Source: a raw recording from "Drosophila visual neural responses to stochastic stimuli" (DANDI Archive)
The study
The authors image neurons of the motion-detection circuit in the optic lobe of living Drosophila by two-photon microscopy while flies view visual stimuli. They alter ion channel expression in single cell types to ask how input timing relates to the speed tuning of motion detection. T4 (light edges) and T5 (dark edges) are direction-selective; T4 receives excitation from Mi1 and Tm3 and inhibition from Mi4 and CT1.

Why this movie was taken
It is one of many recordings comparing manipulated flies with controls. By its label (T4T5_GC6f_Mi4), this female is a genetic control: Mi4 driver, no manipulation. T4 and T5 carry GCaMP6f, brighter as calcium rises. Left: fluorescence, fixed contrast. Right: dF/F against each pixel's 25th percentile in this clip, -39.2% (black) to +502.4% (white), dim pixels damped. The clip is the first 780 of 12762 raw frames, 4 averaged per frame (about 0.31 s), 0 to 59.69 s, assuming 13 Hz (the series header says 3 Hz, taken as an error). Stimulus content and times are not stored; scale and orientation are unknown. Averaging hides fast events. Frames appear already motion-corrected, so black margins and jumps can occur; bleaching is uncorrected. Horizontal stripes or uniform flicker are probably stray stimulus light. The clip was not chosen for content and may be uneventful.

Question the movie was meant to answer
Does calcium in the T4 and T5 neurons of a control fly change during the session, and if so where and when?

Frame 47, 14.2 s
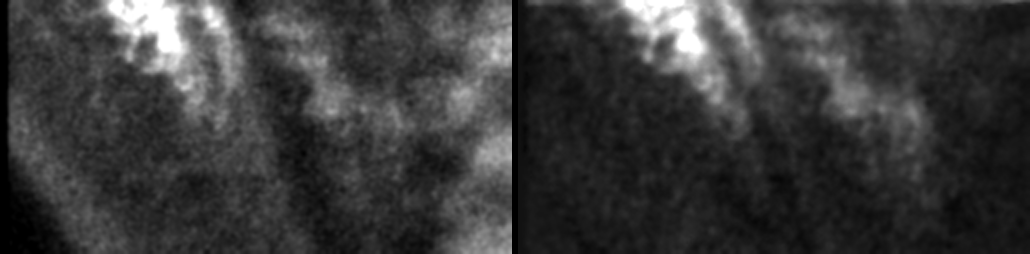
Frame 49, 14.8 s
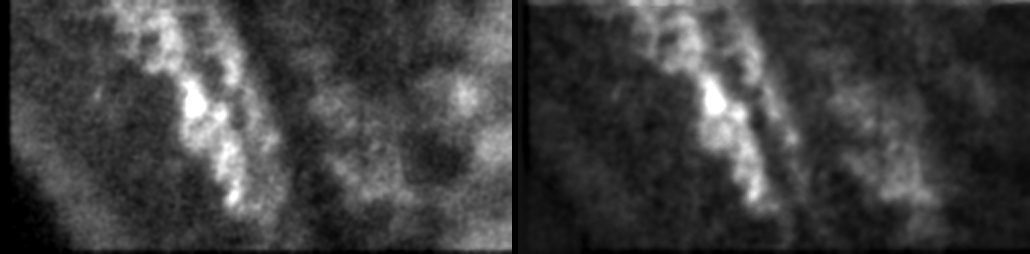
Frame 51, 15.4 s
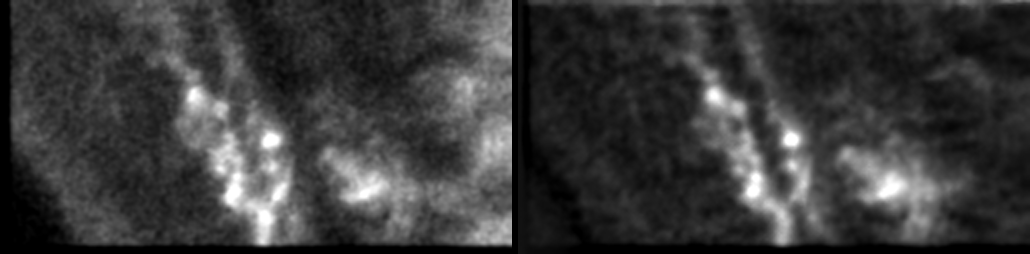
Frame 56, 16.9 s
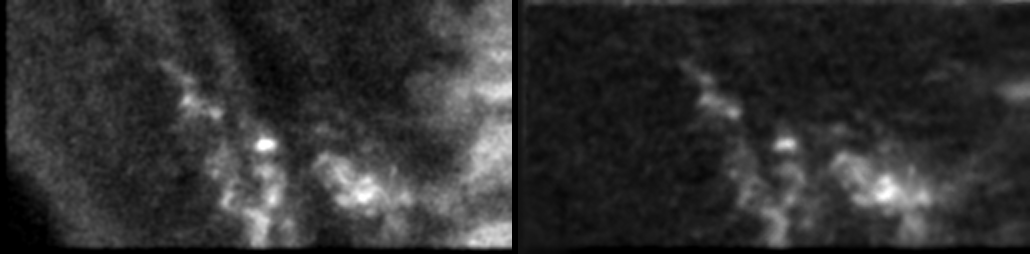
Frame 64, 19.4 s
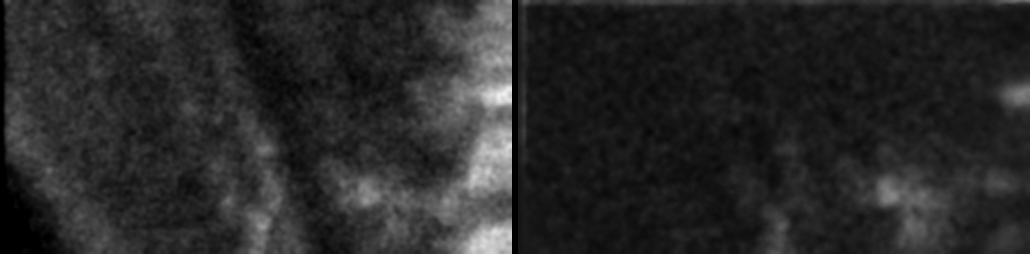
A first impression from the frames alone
Activity may come in roughly 12 s epochs, and the order of weak and strong responses reverses with wave direction. The notes treat the weak frontless rises as separate, unexplained events. Grouped in time, activity starts near 8.3, 20.9, 31.7, 44.0 and 57.2 s, about 11 to 13 s apart. The first four groups each hold one strong wave and one weak, spread-out response a few seconds apart. When the wave runs in the first direction, the weak response comes first (8-12 then 13 s; 21-25 then 26 s). When it runs the other way, the weak response follows (32 then 35-38 s; 44 then 48-51 s). Screen-light phases (brightening near 8 and 31 s, dimming in the second and fourth groups) fit one slow light or dark edge per epoch. Inference: one edge crosses both the strips' visual space and a second, poorly driven group of cells, so reversing the edge reverses the order. The weak episodes would then be neither spontaneous nor separate stimuli. Four epochs are few, and a fixed list of different stimuli could give this order by chance.

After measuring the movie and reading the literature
Probably a reversing edge sets response order
In one fly's motion-sensing cells, a weak response came before the strong wave in the two groups where waves ran one way and after it in the two where they ran back, probably because one light or dark edge crossed the screen every 12 seconds and then reversed, although the stimulus was not recorded.

T4 and T5 cells form a map of visual space and prefer light or dark edges moving one way (PMC8769539, opened). If one edge crosses the screen and later returns, cells at the far end should fire late, then early. The reader proposed this for the order of weak and strong responses. The order is real in this clip; the cause is probable but not proved, and would be ordinary.

Not testable here: the stimulus was not stored, receptive fields cannot be mapped, and the clip is the first 60 s of about 982 s, so each direction and polarity occurs essentially once. The key test, mirrored latencies within each fly, was only partly passed.

Seen: in 4 of 4 complete groups of the main clip the weak response precedes the strong wave when the wave runs one way and follows it when the wave runs back. Wave direction is clear in all three strips (|rho| 0.94-0.98). Weak and strong sizes overlap somewhat, and in the outer strip three weak events have slopes opposite to their own strong wave, which a single sweep does not predict.

Screen light in other flies gives a partly independent clock: one brightening or dimming per approx. 12.3 s in 4 of 4 flies computed. Patterns return after approx. 49 s as best lag in main and 4 of 5 others, near-tied in two. This suggests light edge, dark edge, then both reversed.

Against a spatial-shift null, mirrored latency holds in 3 of 12 opposite-direction pairs: main dark, and other4 light and dark, depending on threshold. Two flies lean the right way without passing, one light pair leans the wrong way, and the motion-corrupted fly shows nothing. Same-direction light and dark epochs agree in 6 of 12 pairs. Between flies, light-epoch latencies anticorrelate (r -0.84, p 0.037, n=6) but dark ones do not (p 0.38). The shape of the light ramp does not decide.

The weak group is least certain. The deep cluster swaps as predicted in light epochs (60/73 blocks early, 56/56 late), but in dark epochs only 15/33 blocks there and 18/48 at the border swap. The same cells, or out-of-focus tissue, responding to distant brightness change remains possible.

Averaging to 0.31 s leaves only three or four samples per wave, so speeds are coarse, but it cannot create or reverse a front across 200 pixels. Nor can small registration shifts. A single plane admits out-of-focus signal into the weak events. Excerpting could have made four regular groups look like a rule.

ON and OFF edges are routine for finding T4/T5 terminals (PMC13211874, opened). The source paper could not be opened. What is left is a likely stimulus timetable, not new biology.

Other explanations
(a) Eight separate edges, weak ones orthogonal: 15%. For: 49 s cycle; weak events lack a front along the strips. Against: light changes over approx. 4-6 s and then stays flat, so no second edge is visible in the plateau; onsets alternate approx. 5 and 8 s. 
(b) Two partial edges per epoch, or a display gap: other4 light pauses mid-ramp. 7%. 
(c) Spontaneous weak episodes: 3%. Against: locked to light changes, and the 57 s event repeats the 8 s pattern (r 0.86), but that is one repeat. 
(d) Uniform stray light contributes (the gap trace rises too) but does not explain patterned regions. 
(e) For the weak-event sub-claim: the same cells or out-of-focus tissue respond weakly to distant luminance change or reflections. 45%; the strips' own weak rises, and their opposite slopes, leave it open. 
(f) Chance order: 4 of 4 gives 1/16 to 1/8 with free pairing, so order alone is weak evidence.

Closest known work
PMC8769539 (opened), nearest: GCaMP6f in T4/T5 terminals, full-contrast ON and OFF edges at 20 deg/s in four or eight directions, receptive fields mapped to retinotopic position. Same: edges, opposite directions, retinotopy. Differs: pseudo-random order; no weak/strong order reversal in the passages read. 
PMC13211874 (opened): T4/T5 recordings always start with ON and OFF edges in four directions for ROI selection. Same practice, different question. 
PMC5047565 (opened): lobula plate layers for four cardinal directions; gratings. 
PMC5582866 (listing only): T4 ON, T5 OFF, four subtypes. 
Left as new: only the inferred timing of this unlabelled recording.

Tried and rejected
Eight-edge list, my first reading (demoted, not excluded). Clip-start rise as the end of a prior cycle: correlation 0.62 with the 48.5-51.5 s event but 0.63 with 8.6-11 s, not specific. Low-threshold latency correlations; the 85% threshold in a check was post hoc, so a check gives four thresholds and a spatial-shift null, and my earlier count of mirrored flies did not survive it. Light-ramp mirror test uninformative. Dark corner as light meter failed: clipped to zero. other5 peaks dominated by motion.

